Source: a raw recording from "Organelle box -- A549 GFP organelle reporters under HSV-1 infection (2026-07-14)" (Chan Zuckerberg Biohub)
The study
Live A549 human lung adenocarcinoma cells, each well carrying one GFP-tagged organelle marker, are left uninfected or infected with mCherry-tagged herpes simplex virus 1 (MOI 3) and imaged on a spinning-disk confocal. For this marker there are 16 uninfected fields (wells A1, B1) and 32 infected fields (C1, D1).

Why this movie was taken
It is one of the no-virus controls to compare with infected fields; nobody chose it for what it shows. Four panels of one field: top left, GFP-NCLN (endoplasmic reticulum marker), a maximum projection that may not span the cells' whole depth; top right, label-free phase, one plane; bottom left, the virus's mCherry channel, one plane; bottom right, Hoechst (DNA), one plane. Seven frames, at 0, 3, 6, 9, 12, 15 and 18 h after virus was added to the infected wells; 0.351 µm per pixel. Fluorescence is shown at fixed contrast with gamma 0.7, and the brightest parts can saturate. Bleaching, drift and focus are not corrected. Cells can move, divide or detach unseen between frames.

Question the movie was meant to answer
Without virus, what do the cells, their NCLN signal and their nuclei look like over 18 h, and does anything change?

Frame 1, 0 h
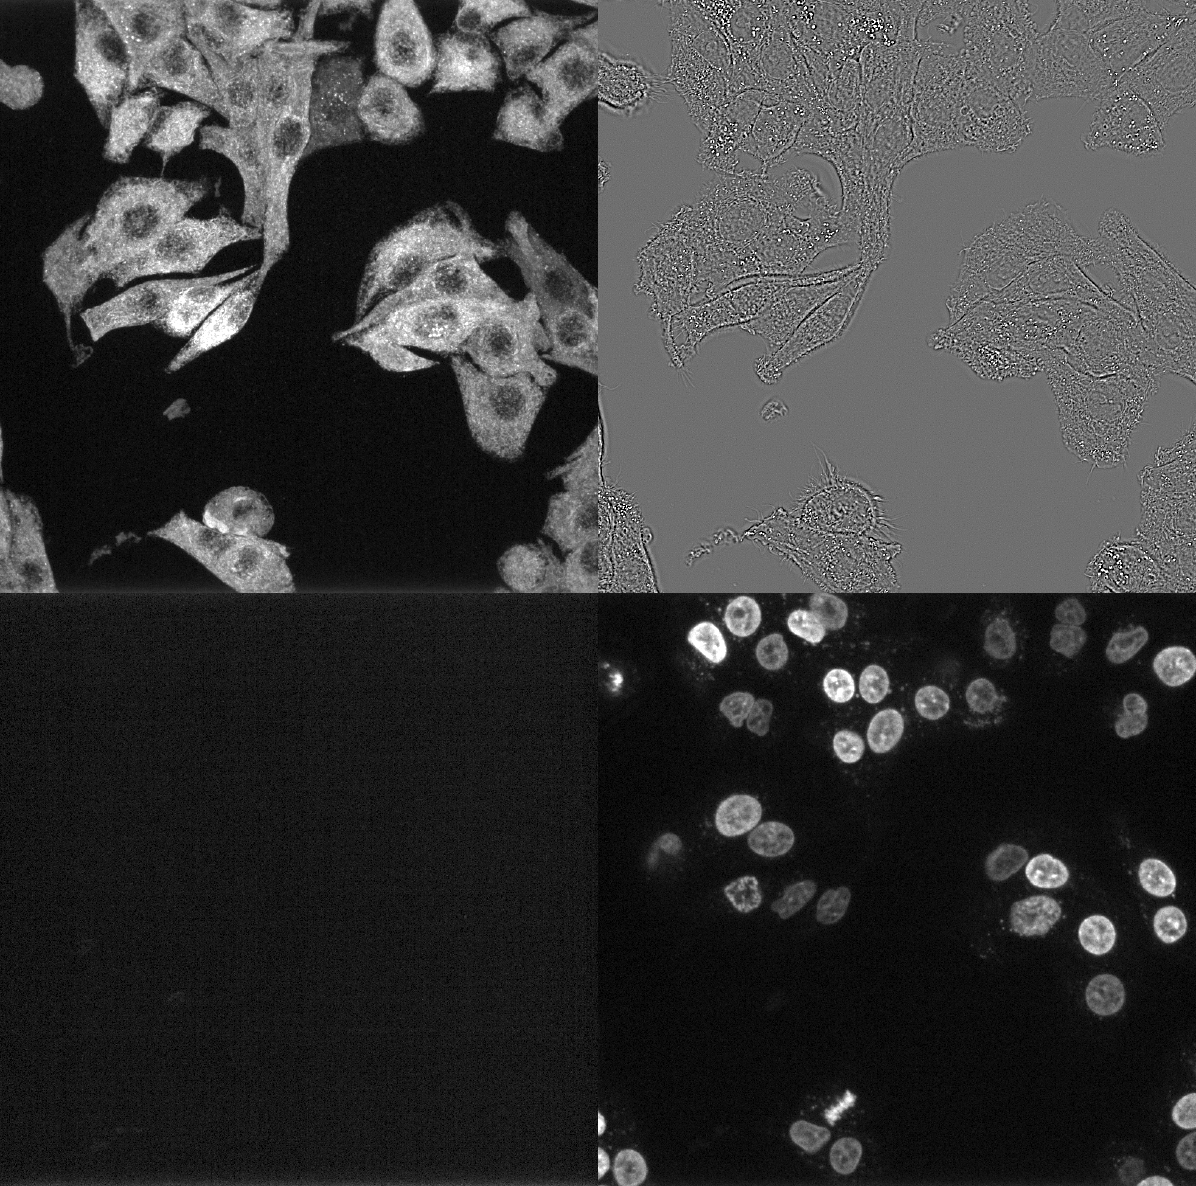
These are A549 cells, a lung adenocarcinoma line that spreads as flat epithelial islands and migrates and divides readily when space is free. NCLN (nicalin) is an ER membrane protein; in other work it joins NOMO and TMEM147 in a complex at the translocon that helps insert multipass membrane proteins. Its GFP tag therefore reports the ER, which HSV-1 relies on to make its glycoproteins. This well has no virus, so it shows what growth, division and 18 h of imaging do on their own.

The cells start out spread and proliferating, in islands separated by open substrate. NCLN fills the cytoplasm out to thin cell tips with a fine granular texture and is weaker over the nuclei, as expected for ER; its level varies, with one cell in the upper island clearly dimmer. Most nuclei are smooth interphase ovals. One cell near the bottom is in metaphase: its chromosomes form a compact plate, its rounded body is held by retraction fibres, and NCLN is reduced around the plate. Two nuclei with coarse, clumped chromatin are possibly in prophase. A rounded cell at the left edge has compact bright DNA, so it could be dividing or dying. The mCherry channel shows no cellular signal beyond faint background, consistent with no infection.

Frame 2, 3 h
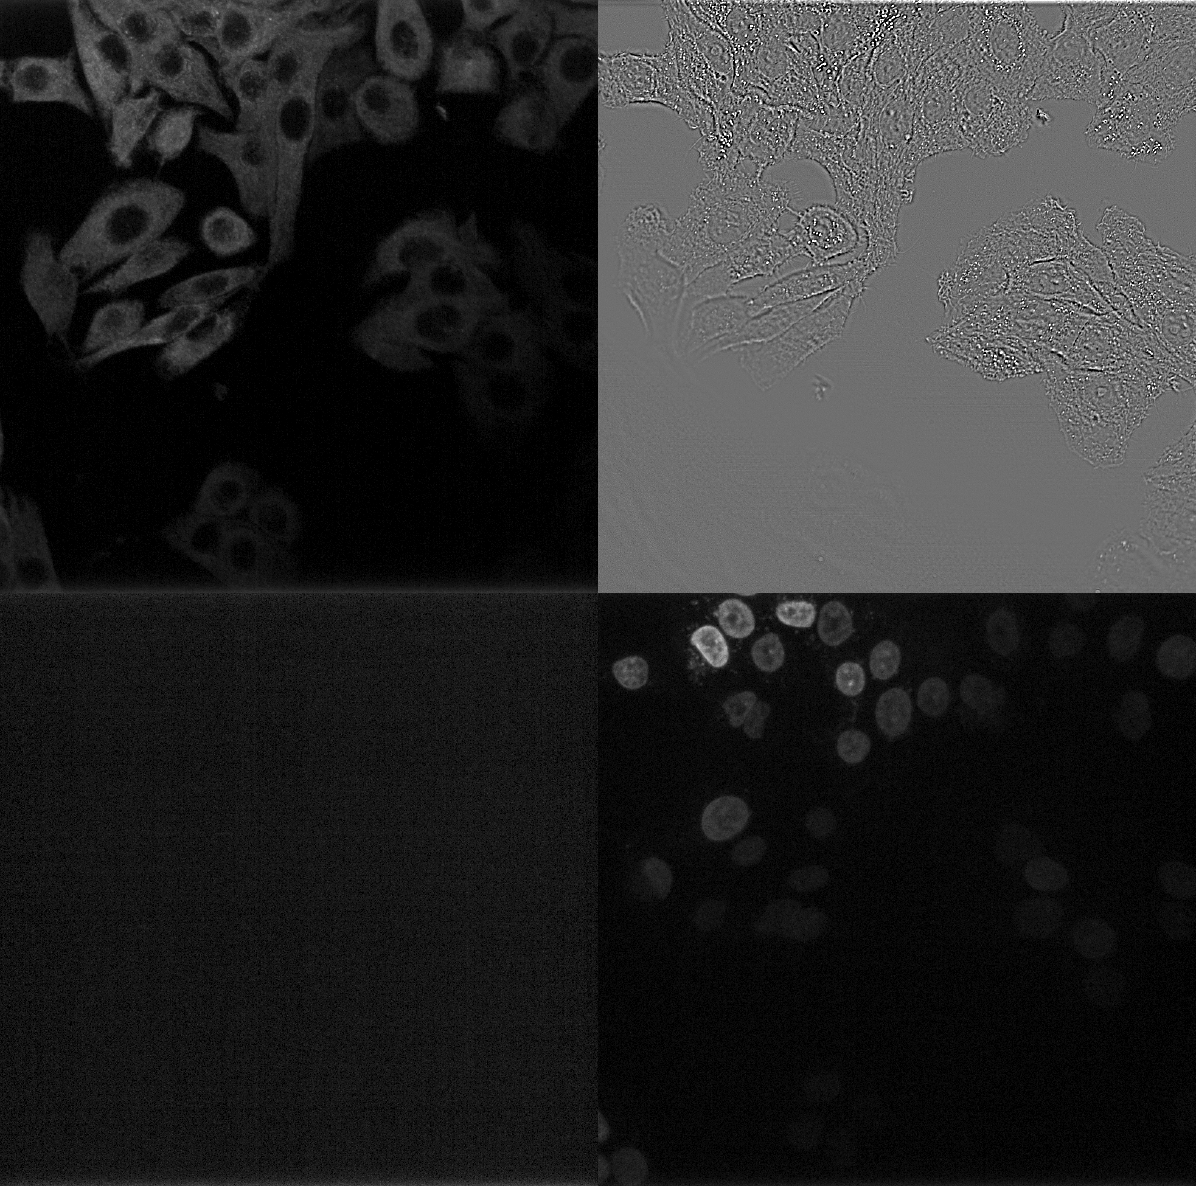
Over these 3 h the uninfected cells go on dividing and rearranging. The lower metaphase cell has completed mitosis: its cluster now holds four interphase nuclei instead of a plate and two nuclei, each ringed by NCLN, so the daughters have rebuilt nuclei and re-spread beside their neighbours. The left-central island goes from about six nuclei to eight, several of them small, so two more cells probably divided, perhaps including the one with clumped chromatin; migration could also contribute. One cell there is still rounded around a single nucleus. The clumped nucleus in the right island remains undivided, which weakens the prophase reading.

The compact cell at the left edge appears to have spread with a smooth nucleus, arguing against death.

NCLN and Hoechst dim together, most strongly toward the lower right, while phase detail also fades below; this points to focus or sample tilt rather than ER loss. No mCherry signal appears.

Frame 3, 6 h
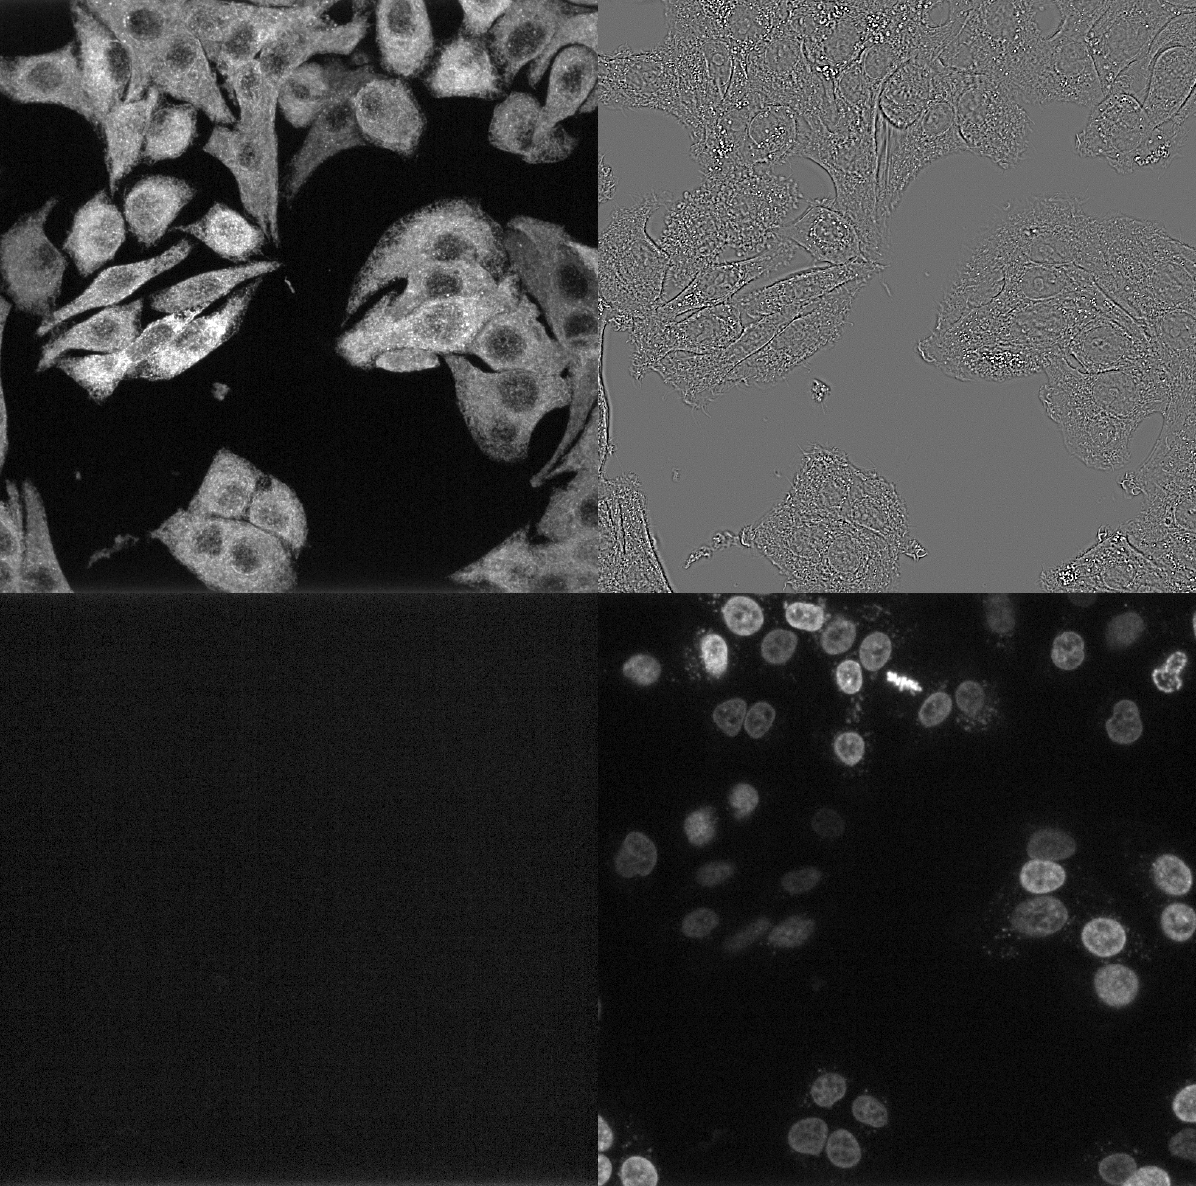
The uninfected cells are still cycling, and their ER is intact. NCLN has recovered across the field together with Hoechst and phase detail, even in the lower islands that had nearly vanished, which supports focus or tilt as the cause of the 3 h dimming.

In the left-central island, the large cell with one big nucleus has been replaced by two smaller, compact cells with a nucleus each, so it very probably divided and shared its ER between daughters. Beside them, the rounded cell has spread into a tapered shape. In the upper island, an elongated cell has withdrawn its long process and rounded up; its large nucleus is now a dense metaphase plate. At the upper right, one nucleus has become irregular and clumped, perhaps in early mitosis, though abnormal lobing or death is possible.

In the lower cluster, two nuclei share NCLN with no visible border, so that cell may be binucleate. mCherry remains absent.

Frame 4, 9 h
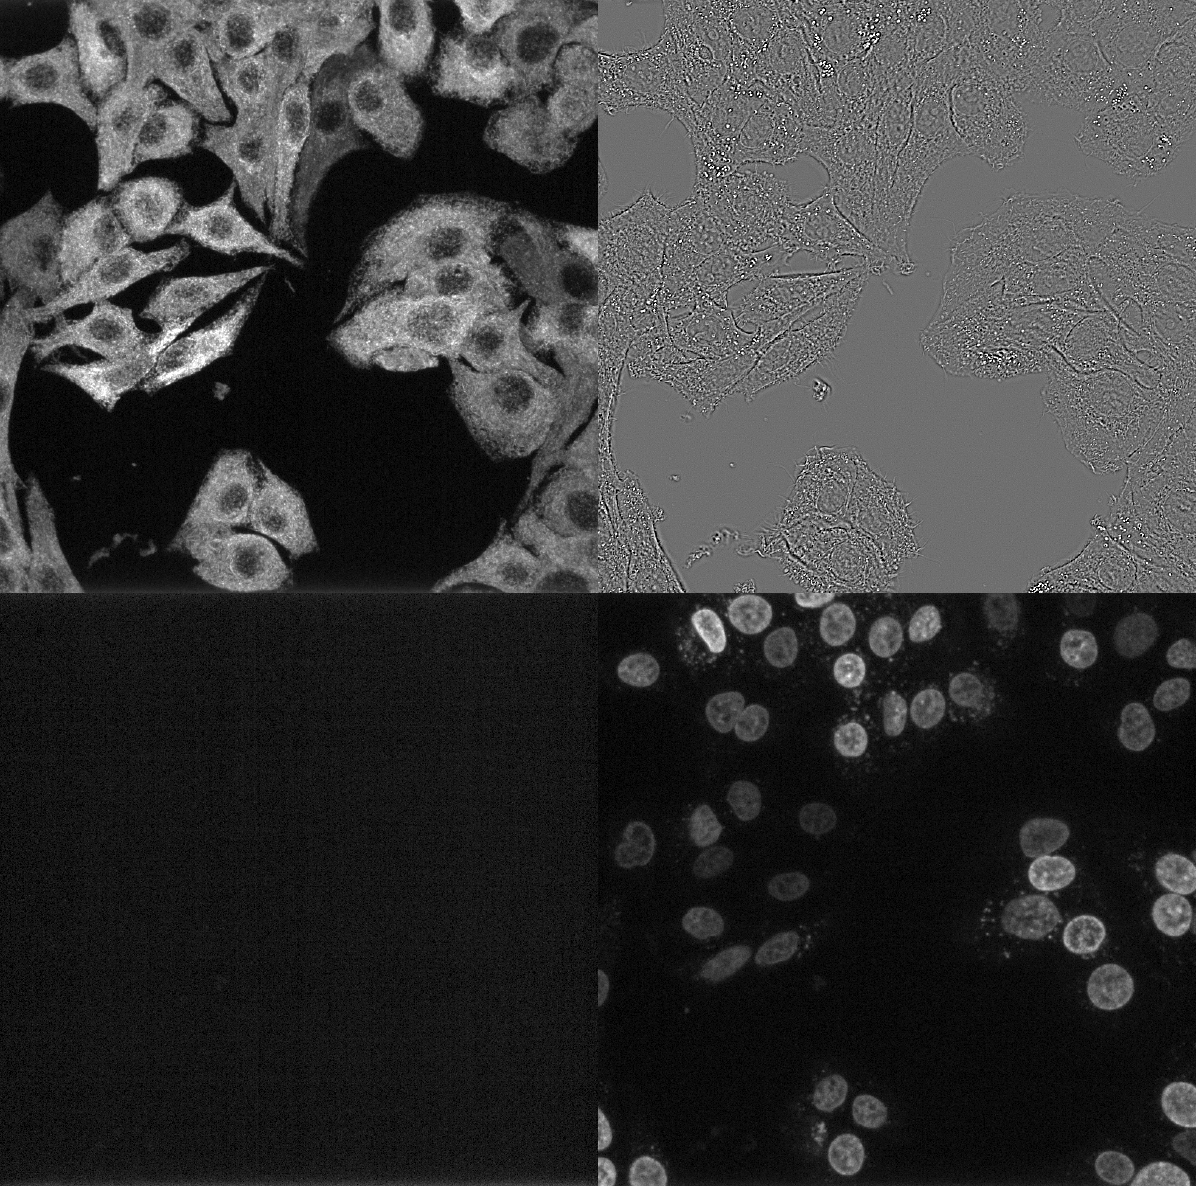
The uninfected cells complete more divisions and spread into the gaps, with no sign of ER breakdown. In the upper island the metaphase plate is gone and two additional interphase nuclei lie nearby. One is in a slim cell that has stretched along its neighbours, probably a re-spread daughter. At the upper right, two small smooth nuclei replace the clumped one, which favours early mitosis over abnormal lobing or death.

The left-central island keeps its number of nuclei. The two daughters born there by 6 h are re-spreading at different rates: one has flattened, while its probable sister is still rounded around one smooth nucleus. The cell that was rounded at 3 h has extended a process to the upper island's tips. Cells from the left edge now touch this island too.

The possibly binucleate cell in the lower cluster now shows one nucleus in both NCLN and Hoechst, with small Hoechst specks near the lost one. Nuclear breakdown or death of an overlapping cell is possible, but similar specks surround healthy nuclei, and departure or overlap cannot be excluded. mCherry remains absent.

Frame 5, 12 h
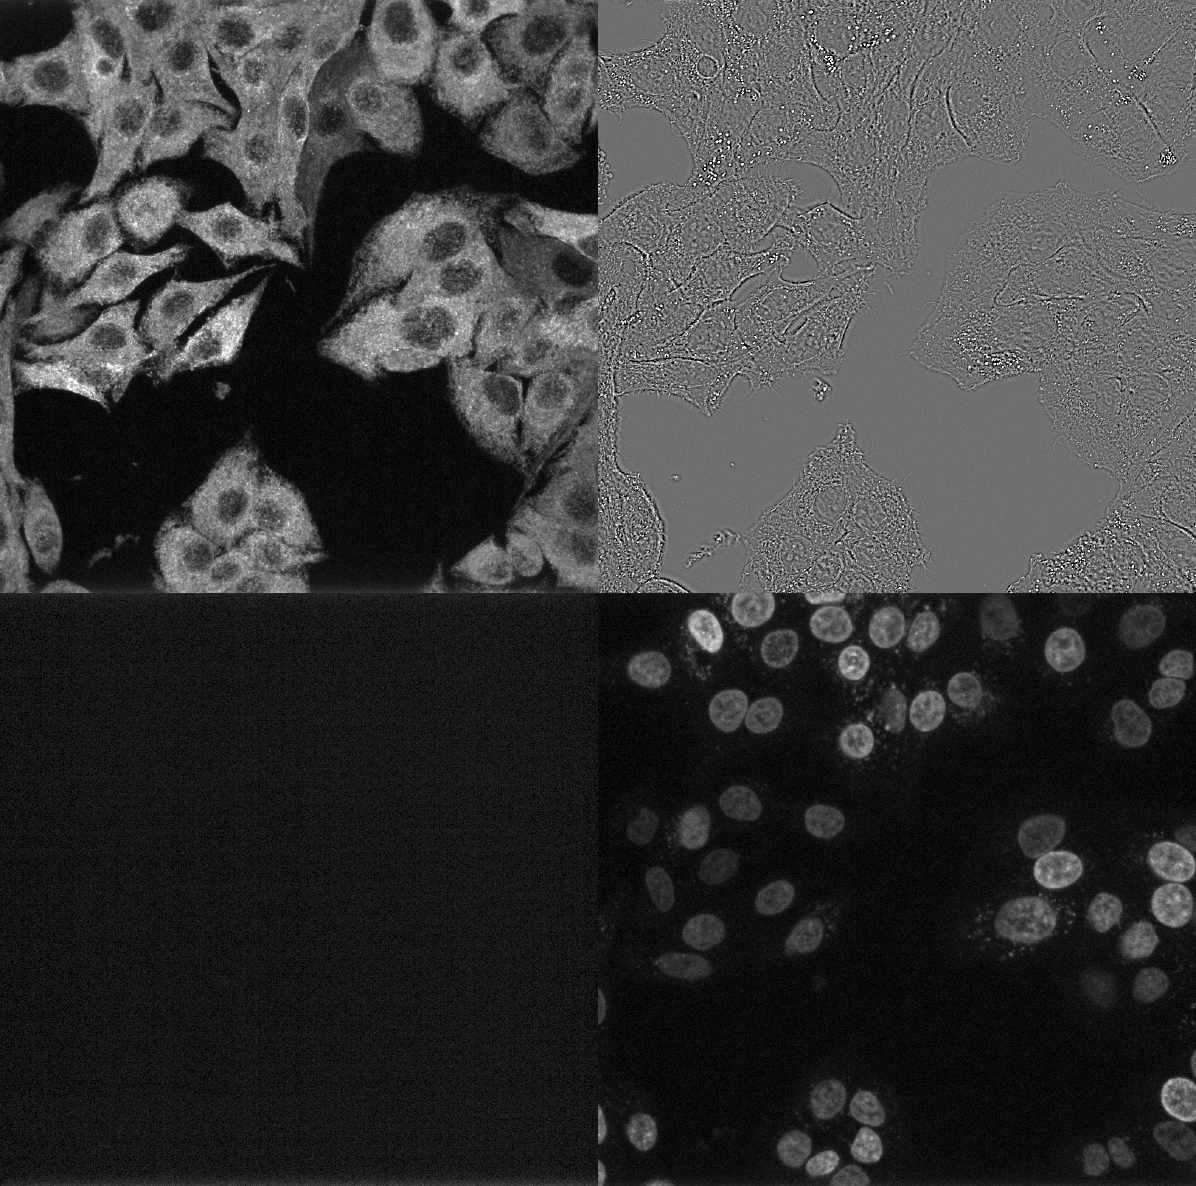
Proliferation now outpaces any visible loss, and divided cells settle back into their islands with intact ER. In the right island, the cell at the lower margin with one large nucleus is replaced by two smaller cells, each with its own nucleus. Just above them, two small nuclei occupy the place of one round nucleus, so two divisions probably finished there unseen. Near the lower right, a close pair of small nuclei in compact cells suggests another recent division. The lower cluster rises from three nuclei to about six, more than one division can readily explain, so cells probably also entered from outside the field. Its perinuclear specks are gone without a condensed nucleus, leaving death unsupported.

The rounded cell in the left-central island, one of the pair born by 6 h, still has one smooth nucleus. It is therefore probably a daughter slow to re-spread, not a cell entering a new mitosis. The upper island's dim-NCLN cell stays dim, at roughly half the field's typical level, suggesting a stable expression difference. mCherry remains absent.

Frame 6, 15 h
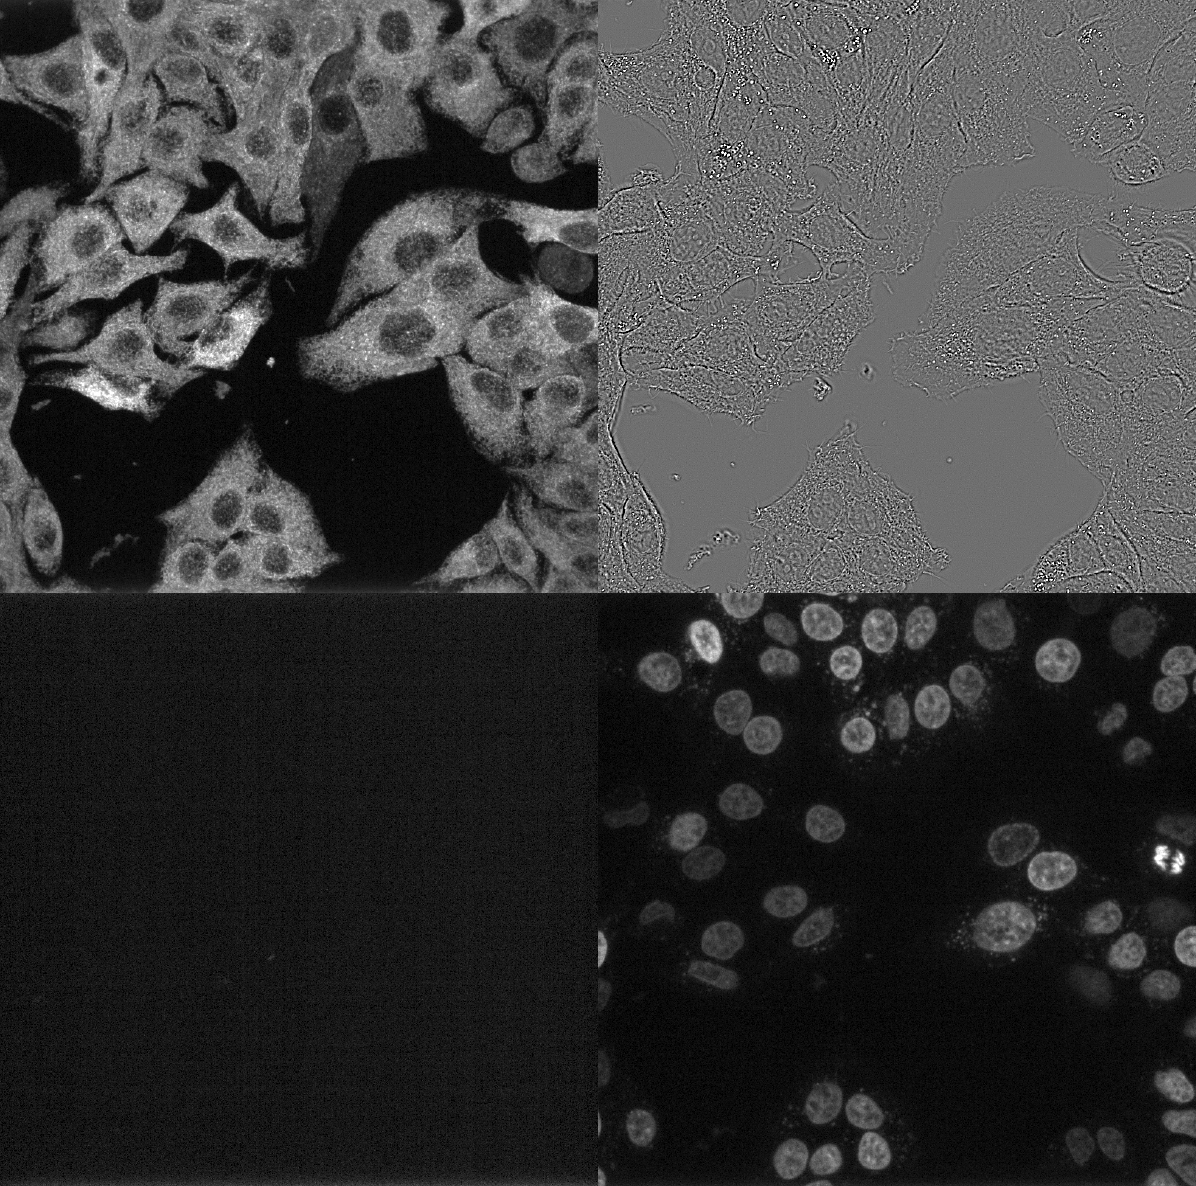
The uninfected cells are still dividing at 15 h. At the right island's edge, a cell with an interphase nucleus at 12 h has rounded up and pulled back, opening a gap beside it. Its chromosomes now form two dense, roughly parallel masses about 7 µm apart, so it is most likely in anaphase. Its NCLN was already dim before rounding, so mitosis did not cause the weak signal.

At the upper right, one large nucleus has been replaced by two small ones in a pair of compact, rounded cells, almost certainly fresh daughters that have yet to spread. In the upper island, one nucleus has probably become two in the same way, while the recent pair near the lower right has elongated.

The left-central rounded cell has flattened into a polygon with one nucleus. As it arose in the division finished by 6 h, this is probably late re-spreading of a daughter, at least 6 h after birth. Two neighbours keep the bright NCLN they already had at 12 h, a little over twice the typical cell level, so this is a standing difference in expression or thickness, not a new response. The only new mCherry speck coincides with extracellular debris, so it does not suggest infection.

